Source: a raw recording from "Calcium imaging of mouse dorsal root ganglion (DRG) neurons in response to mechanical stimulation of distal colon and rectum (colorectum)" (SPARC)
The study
The authors keep dorsal root ganglia (T12 to S1) connected to the colorectum ex vivo in 32–34°C Krebs solution, stimulate the colorectum mechanically (distension, mucosal shear) and then chemically, and record which neurons respond and in which ganglia.

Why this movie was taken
It is one of many recordings made to survey colorectal afferents ganglion by ganglion; it was not chosen for what it shows. It films a T13 ganglion from mouse 20200825 (zymosan group; sex and age not given). VGLUT2 sensory neurons express GCaMP6f, brighter when calcium rises; only a small share of a ganglion's neurons serve the colon. The stimulus, read from the file name, is probably graded distension (steps from 15 to 60 mmHg); onset times are not recorded. Left: widefield fluorescence, reduced in size. Right: the same field aligned, showing local rise over baseline relative to surroundings (black none, white 6%), lightly smoothed; it hides field-wide changes, and focus shifts, movement or debris can light it up. Rings or crescents there during tissue shifts are probably dust. 175 frames, one kept in 7, so brief events may be missed. No time stamps or scale; complete recordings in the series last about 30–35 s.

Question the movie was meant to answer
Do any neurons in this ganglion change their calcium signal during the recording, and if so which, when and for how long?

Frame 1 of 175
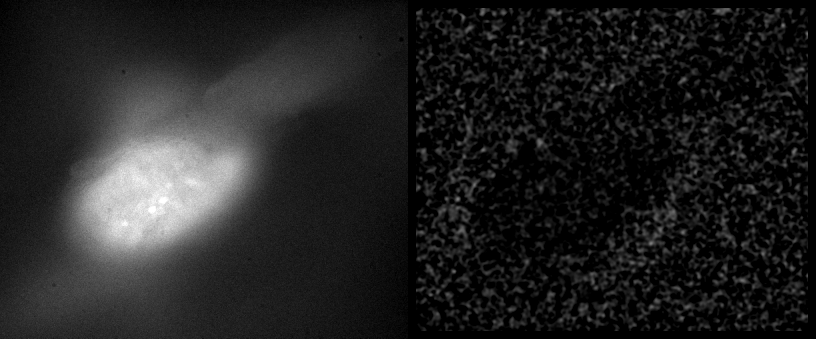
This T13 dorsal root ganglion holds the cell bodies of spinal sensory neurons, packed into an oval swelling, with fainter trunks of axons, probably root and spinal nerve, leaving from its two ends. Each neuron sends one axon branch to the periphery and another toward the spinal cord. In colonic afferents, stretch of the gut wall opens mechanically gated channels in the endings, and the resulting spikes travel up the axon. When they invade the soma, voltage-gated calcium channels open, calcium binds GCaMP6f, and the cell brightens within a fraction of a second, then dims over a second or so as calcium is pumped out or stored. Distension, if that is the stimulus, therefore asks which few somata are wired to the colon and how long they fire; zymosan may have sensitised them.

At this moment the ganglion appears to be at rest. A small cluster of somata outshines the diffuse glow of its neighbours, but their steady brightness could reflect high GCaMP expression, raised resting calcium or a position near the focal plane. None of them stands out in the rise-over-baseline map, which holds only speckle and weak patches along the ganglion's margin, more like noise or slight tissue movement than firing.

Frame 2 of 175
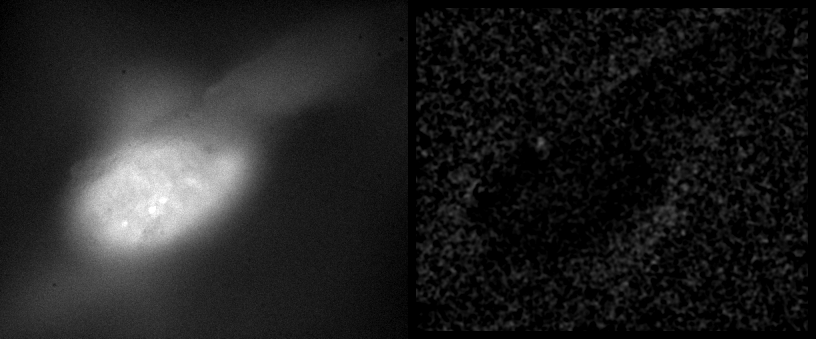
The ganglion is still at rest: no soma has brightened beyond the frame-to-frame flicker, and the bright cluster holds the same intensity as before, so those cells are not gaining calcium over this interval. Their glow therefore looks like a steady property, such as indicator level or depth, rather than a response caught midway.

The faint band of apparent rise persists along one flank of the ganglion, outside the packed cell bodies. A firing neuron would give a compact, soma-sized spot, so this broad strip is not neuronal; it lies in dim, out-of-focus tissue, where a small change in background glow makes a large percentage. One small, compact spot near the opposite margin appears in both frames. It could be a soma or two with slightly raised calcium, but with no onset here it cannot yet be separated from movement or dust. If a distension step has begun, these neurons do not yet show it.

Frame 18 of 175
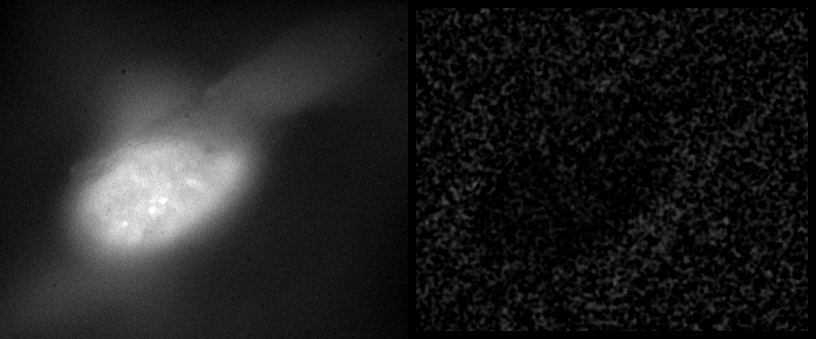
The bright somata stay at rest, but two small sites at the ganglion's margin change in a way that could be neuronal. The weak spot noted earlier fades slowly, while a second one, about two soma widths further into the ganglion, switches on around frame 5, is clearest around 9 to 10, and is gone by about 15. At typical recording length the second rise lasts roughly two seconds, about right for a neuron that fires a few spikes and then clears its calcium.

Both spots are present together from frames 5 to 9, so one drifting particle cannot explain them. The fluorescence itself rises by about 2 to 3% at the second site, compactly and without the paired dark edge that a tissue shift would leave. No cell outline can be seen there, however, so the source may be somata lying out of focus, and I hold the neuronal reading as tentative.

The diffuse band along the opposite flank weakens gradually while the dim background fades across the field, so it reflects that fading rather than spiking. If distension has begun, no neuron here shows the sustained rise expected of a strongly driven colonic afferent.

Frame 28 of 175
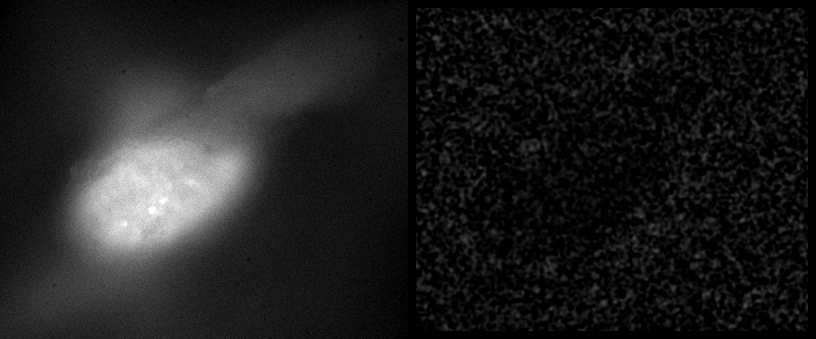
A third small site at the margin now gains and slowly loses a little calcium signal, while the rest of the ganglion stays quiet. Just inside the edge facing the faint, out-of-focus tissue, a roughly soma-sized patch builds from about frame 18, is clearest at 23, and weakens gradually through 28 without disappearing in between. The fluorescence there rises by about 2 to 3%. At typical recording length that is a rise of about a second and a slower fall, which would suit a short run of spikes followed by clearance.

This patch lies at the margin itself, beside the first spot and closer to the edge than the second, and both earlier sites are near baseline now. Three fixed places brightening at different times would fit separate neurons, or a process in the overlying tissue; with no cell outline visible I would still not call it a response.

The bright somata show no rise over baseline, and the band along the opposite flank keeps fading. If distension has begun, either the pressure is still below threshold for colonic afferents here, or few or none of the visible somata supply the colon.

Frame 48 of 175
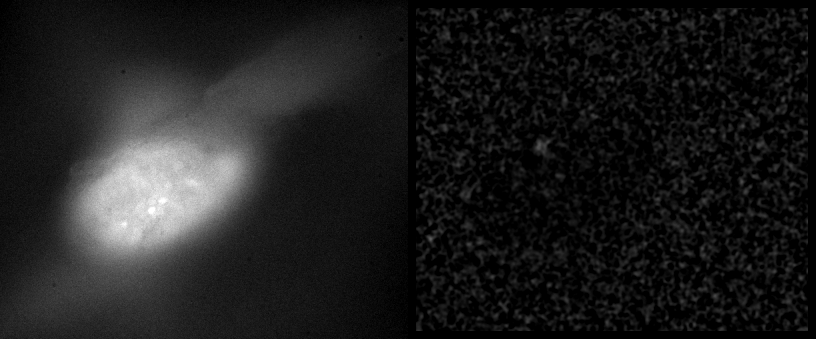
Two of the marginal sites take turns. The inner one, active around frame 9, rises again from about 29 to 37 as the patch of frame 28 fades, and is lost in the speckle from 38 to 44. Then the outer site, the one already raised at the start, rises from about 45 and is clear at 48. If neurons are responsible, each rise is a small calcium entry from a few spikes, lasting one to two seconds at the inner site at typical recording length, with calcium cleared before the next.

The inner and outer spots are about two soma widths apart, so this is not one cell firing twice. Each has now come back at its own earlier position, which argues against a drifting particle, and two or three neighbouring neurons firing sparsely is the simplest cellular explanation. The fluorescence rises by 2 to 3% at the active site, but no cell outline is visible, so out-of-focus somata or activity in overlying tissue remain possible. The bright cluster still shows no calcium rise, so if distension has begun, it has not strongly recruited the visible neurons.

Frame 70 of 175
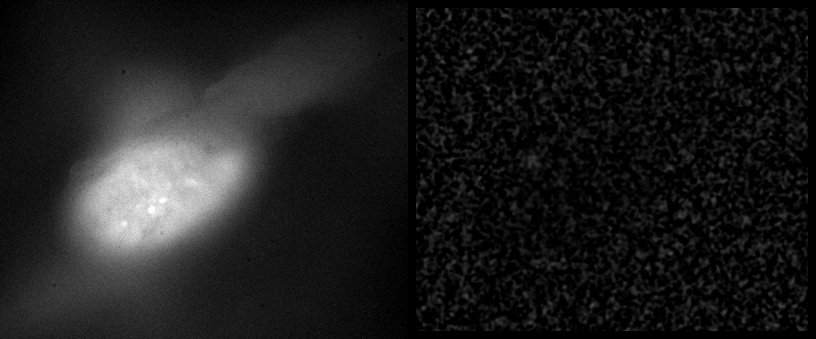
The outer marginal site holds a small calcium-like rise for several seconds and then lets it fall. The compact spot stays within about a soma width of one place from frame 45 to 67, with a peak around 52 to 54, a second around 60, and a decline from 62. If this is a complete recording of typical length, it is raised for about four seconds, longer than the earlier rises. Such a time course would fit an out-of-focus soma receiving spikes at low rate, with a second small burst, then clearing its calcium when firing stops.

The fluorescence itself rises by 2 to 3% here, without the paired bright and dark edges of a tissue shift, though the cell's outline still cannot be made out. As this site fades, the inner site used at frames 9 and 33 becomes active again, from about 66 to 70, so the slightly deeper patch now present is a return to a known place rather than noise. The two overlap briefly, which again suits separate sources. The bright cluster shows no calcium rise, so there is no sign of wider recruitment by any distension.

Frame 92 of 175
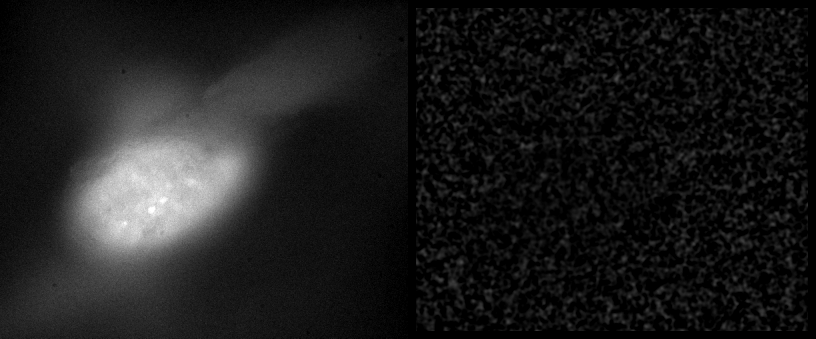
After a quiet spell, the inner marginal site has one more small calcium-like rise. The patch seen at frame 70 is gone by 72, and nothing rises above the speckle there until about 86, when a soma-sized rise returns at the same place and stays for about four frames, through 89. At typical recording length it lasts a little under a second, after roughly two and a half seconds of silence. By 91 to 92 a fainter patch is starting at the site nearer the edge that was active around frame 23.

A neuron firing a few spikes and promptly clearing its calcium could do this, and the exact return of the inner site favours a fixed source with sparse, irregular activity, perhaps spontaneous. The rise is weaker than the earlier ones, about 2% in the fluorescence, and still without a visible cell outline. It is also shorter than the sustained firing expected during a held distension. The bright cluster and other visible neurons show no calcium rise.

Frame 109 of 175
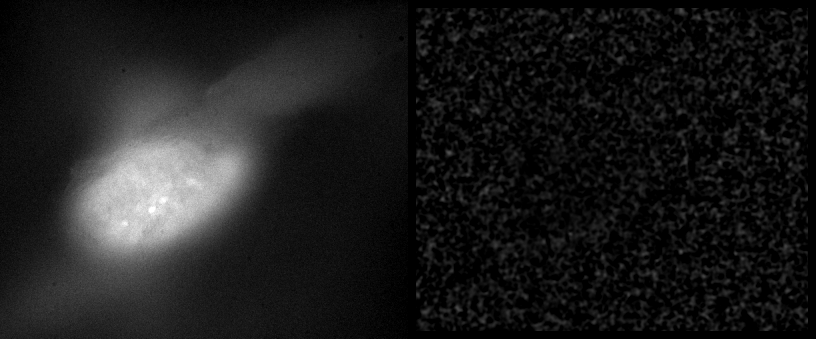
Two marginal sites become active in turn and then fall silent. A weak, soma-sized rise stands at the edge site from about frame 91 to 97, in the place that was active near frame 23, and as it fades the inner site, about two soma widths deeper, rises from 98 to 101. Both are lost in the speckle from 103 through 109. At typical recording length each rise lasts about a second, and the whole episode about two.

The same order, edge site and then inner site, appeared at frames 22 to 37. If neurons are responsible, two neighbours are firing a few spikes each, one after the other, rather than one irregularly active cell. I cannot tell whether the order is chance, shared input, or something moving through the overlying tissue, and the inner site has also fired alone. The fluorescence rises by 2 to 3% at each, but no cell outline is visible. The bright cluster and the rest of the ganglion show no calcium rise, so there is no sign of sustained recruitment by any distension.

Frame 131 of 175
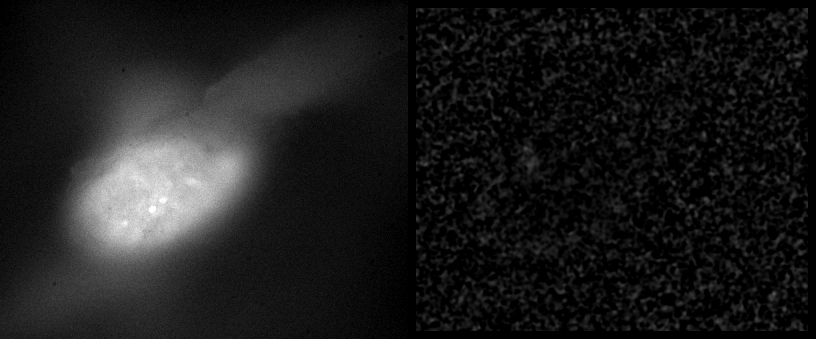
The inner marginal site has two more small calcium-like rises separated by silence. A soma-sized rise is present from about frame 113 to 118 and lost in the speckle from 119 to 125. It returns at the same place at 126, is clearest at 128, and persists at 131. At typical recording length each lasts about a second or a little more and the gap is about one to one and a half seconds, a rhythm that would suit a few spikes, clearance of calcium, then a few more.

Since frame 98 this one place has brightened every 13 to 15 frames, roughly every two and a half seconds, while its neighbours stayed nearly silent, which suits one fixed, sparsely active source better than edge movement. By 131 the patch stretches toward the margin because the edge site is starting again. The fluorescence rises by about 2% but shows no cell outline, so I still call this tentative. The bright cluster shows no rise and no wider recruitment is visible.

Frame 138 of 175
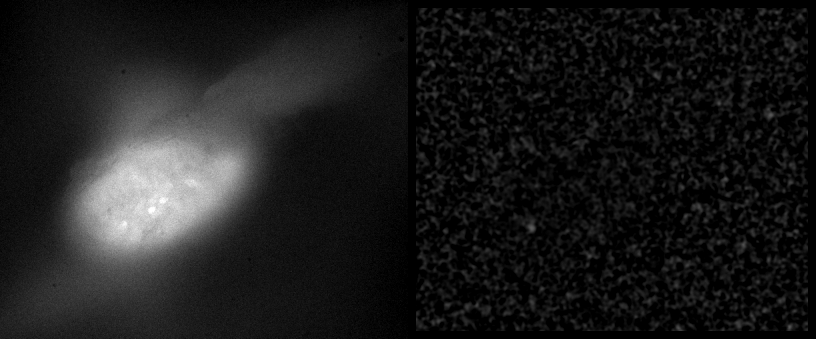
One soma in the bright group is starting a calcium transient, the first rise in this movie that lines up with a distinct cell. By frame 138 a compact, soma-sized rise stands above the speckle at the small bright soma set slightly apart from the main cluster, toward the ganglion's far end. The same spot is already faint at 137, and the cell's own fluorescence creeps up by about 1% from around 135, so the start is gradual, over roughly half a second at typical recording length. A single spike normally reaches its peak in about 0.2 s (in other sensory ganglia, PMC5898788), so this slower start looks more like spikes beginning to add up than one spike. Distension may have reached this afferent's threshold, but spontaneous firing is equally possible.

The rise is still small, and a slight focus shift can light up a bright, sharp-edged soma. Its bright neighbours show no matching rise, which argues somewhat against a shared shift.

At the margin, the inner site fades after 132 and the edge site beside it is weakly raised until about 136, again without a visible cell outline.

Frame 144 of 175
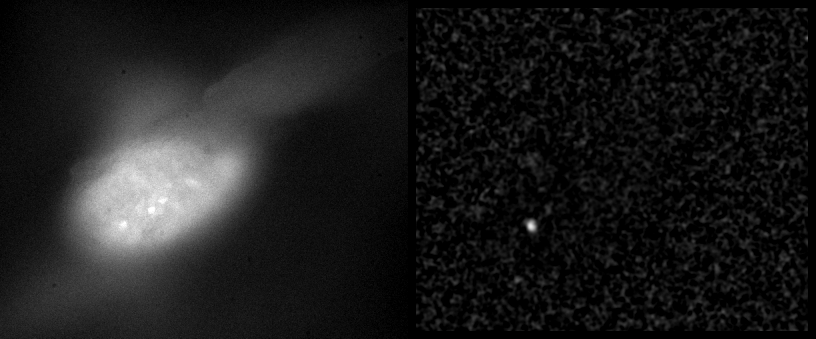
The soma set slightly apart from the main bright cluster is now clearly loading calcium, which confirms the tentative onset at frame 138 and makes this the first convincing neuronal response. Its rise over baseline grows steadily in one fixed place and approaches the map's 6% ceiling by 143 to 144, and the same cell brightens by 6 to 7% relative to its surroundings in the raw fluorescence. A focus or tissue shift is now unlikely, because its even brighter neighbours show no matching rise.

At typical recording length the climb has taken a little over a second. A single spike would normally peak much faster and then decay, so this cell is probably firing repeatedly, each spike adding calcium before the last is cleared. In related colorectal recordings one spike gave about 3% or more, and signals began to add up above about one spike every two seconds (PMC6513768). Growing gut-wall stretch could drive such a train, though without a stimulus record spontaneous firing remains possible. No decline is visible yet.

The inner marginal site is faintly active again at 143 and 144, still unconvincing beside this response.

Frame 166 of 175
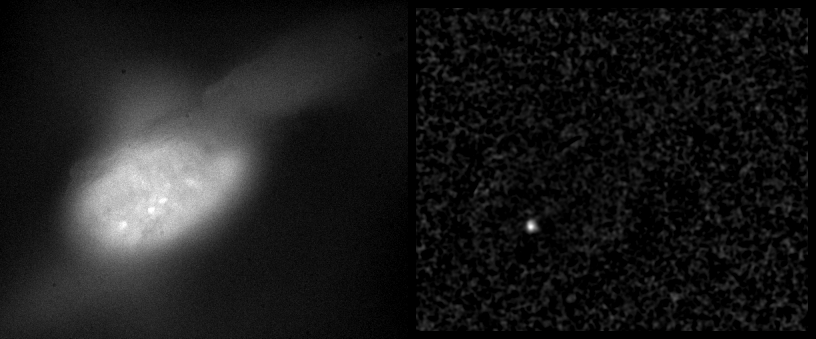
The responding neuron has stopped climbing and is holding its calcium high, so entry and clearance are now roughly balanced. Its rise over baseline stays compact and fixed on the same bright soma from frame 144 through 166, about 6 to 7% above its surroundings in the raw fluorescence. It sags by about 1% around 155 to 158 and is back by 160, slightly more than flicker, as a brief slackening of the spike train would do.

At typical recording length, the soma has been elevated for about five seconds since 138. In related colorectal recordings GCaMP6f returned to baseline within one to two seconds of a spike (PMC6513768), so spikes are probably still reaching this soma; the sampling here is too coarse to count them. A slowly adapting colonic afferent under held distension would behave this way, but ongoing spontaneous firing or mitochondria slowly releasing stored calcium could also sustain the signal.

No neighbour joins it, which fits sparse colonic innervation. The inner marginal site has another small rise until about 148 and then fades, so its flickers do not track this response.

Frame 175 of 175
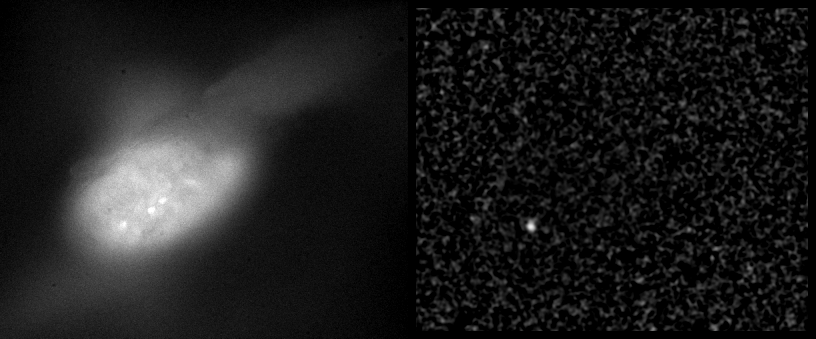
The responding neuron is still holding its calcium high when the recording ends. Its rise over baseline stays compact and fixed on the same soma through frame 175, and its fluorescence is as high over the last five frames as at any time on the plateau, so there is no sign that firing has begun to slow. The stronger speckle in the last frame covers the whole field, so it is noise rather than wider activity.

At typical recording length the elevation has lasted about seven seconds since frame 138, with no recovery seen, so its full duration is unknown. That persistence still suggests repeated spiking, as in a slowly adapting colonic afferent under maintained stretch. The group's earlier work held each pressure step for five seconds (PMC6513768); if the same was done here, the activity outlasts one step. Without stimulus timing, I cannot tell this from spontaneous firing or slow calcium clearance.

So one neuron responds convincingly, late in the movie. Its bright neighbours never join, and the marginal sites stay unproven, with only a weak rise at the inner one around 171 to 173.

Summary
This T13 ganglion holds sensory somata whose endings lie in peripheral tissues, a few of them in the colon, reached through the splanchnic nerves (PMC6288476). When gut-wall stretch opens mechanically gated channels in those endings, spikes travel centrally and can invade the soma. There, voltage-gated channels admit calcium, and GCaMP6f brightens. Times assume a typical recording length, just under 0.2 s per frame shown.

For roughly the first 25 s (frames 1–134), the bright somata glowed steadily without a rise over baseline. Three fixed sites at one margin gave small, intermittent rises of 2–3%, most lasting one to two seconds and one about four. They sometimes overlapped, so they were not one drifting object, but no cell outline was visible there.

From about frame 135, and clearly at 138, one soma set apart from the bright cluster began to gain calcium. It climbed for a little over a second, to frame 144, then stayed 6–7% above its surroundings until the recording ended at 175, about seven seconds after onset. Repeated spikes, with calcium entry balancing clearance, would explain this. Distension is a plausible drive, but its timing is unknown.

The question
Yes: one neuron changes its calcium signal convincingly. It is the small bright soma apart from the main cluster, toward the ganglion's far end. Its rise is absent at frames 1, 28 and 92, starts at about 135–138, is clear by 144, and persists undiminished through 175. It therefore lasts at least seven seconds; the recording ends before recovery.

The movie answers the question partly. Which cell and when it starts are clear, but the full duration is not. The marginal sites change repeatedly and may be neurons out of focus, but they remain unproven. Brief responses elsewhere could have been missed. Without stimulus timing, the movie cannot show that distension caused the response.

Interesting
1. The responding neuron ramps to a plateau instead of peaking and decaying. This could mean slowly adapting firing or slow calcium clearance. In a companion recording of this ganglion (20200825_T13_Lyr2_2), a soma at the same place rises and then falls back to baseline in about two seconds. If it is the same cell, it can clear calcium quickly, which favours continued spiking here. I am confident of the plateau and moderately so of its cause. Recording spikes alongside calcium, with pressure logged, would test it.

2. The neuron was already brighter than most at rest, whereas even brighter neighbours stayed silent. Resting brightness therefore does not predict recruitment here. It could reflect indicator level, depth or raised calcium. I am fairly sure of the contrast, but one responder cannot establish a rule. Ratiometric imaging and retrograde labelling from the colon would test resting calcium and target.

3. The marginal sites flicker from the start without following the late response, and the inner one recurs about every two and a half seconds between frames 98 and 131. They could be neurons firing sparsely, perhaps sensitised by zymosan, or activity in overlying tissue. The rises are compact and do not follow tissue shift at the inner site, so they are probably real signals; my confidence that they are neuronal is moderate to low. The inner and outer sites show no comparable rises in the companion recording. Unstimulated, full-rate recordings at several focal depths in zymosan and control mice, with spike blockade, would distinguish these.

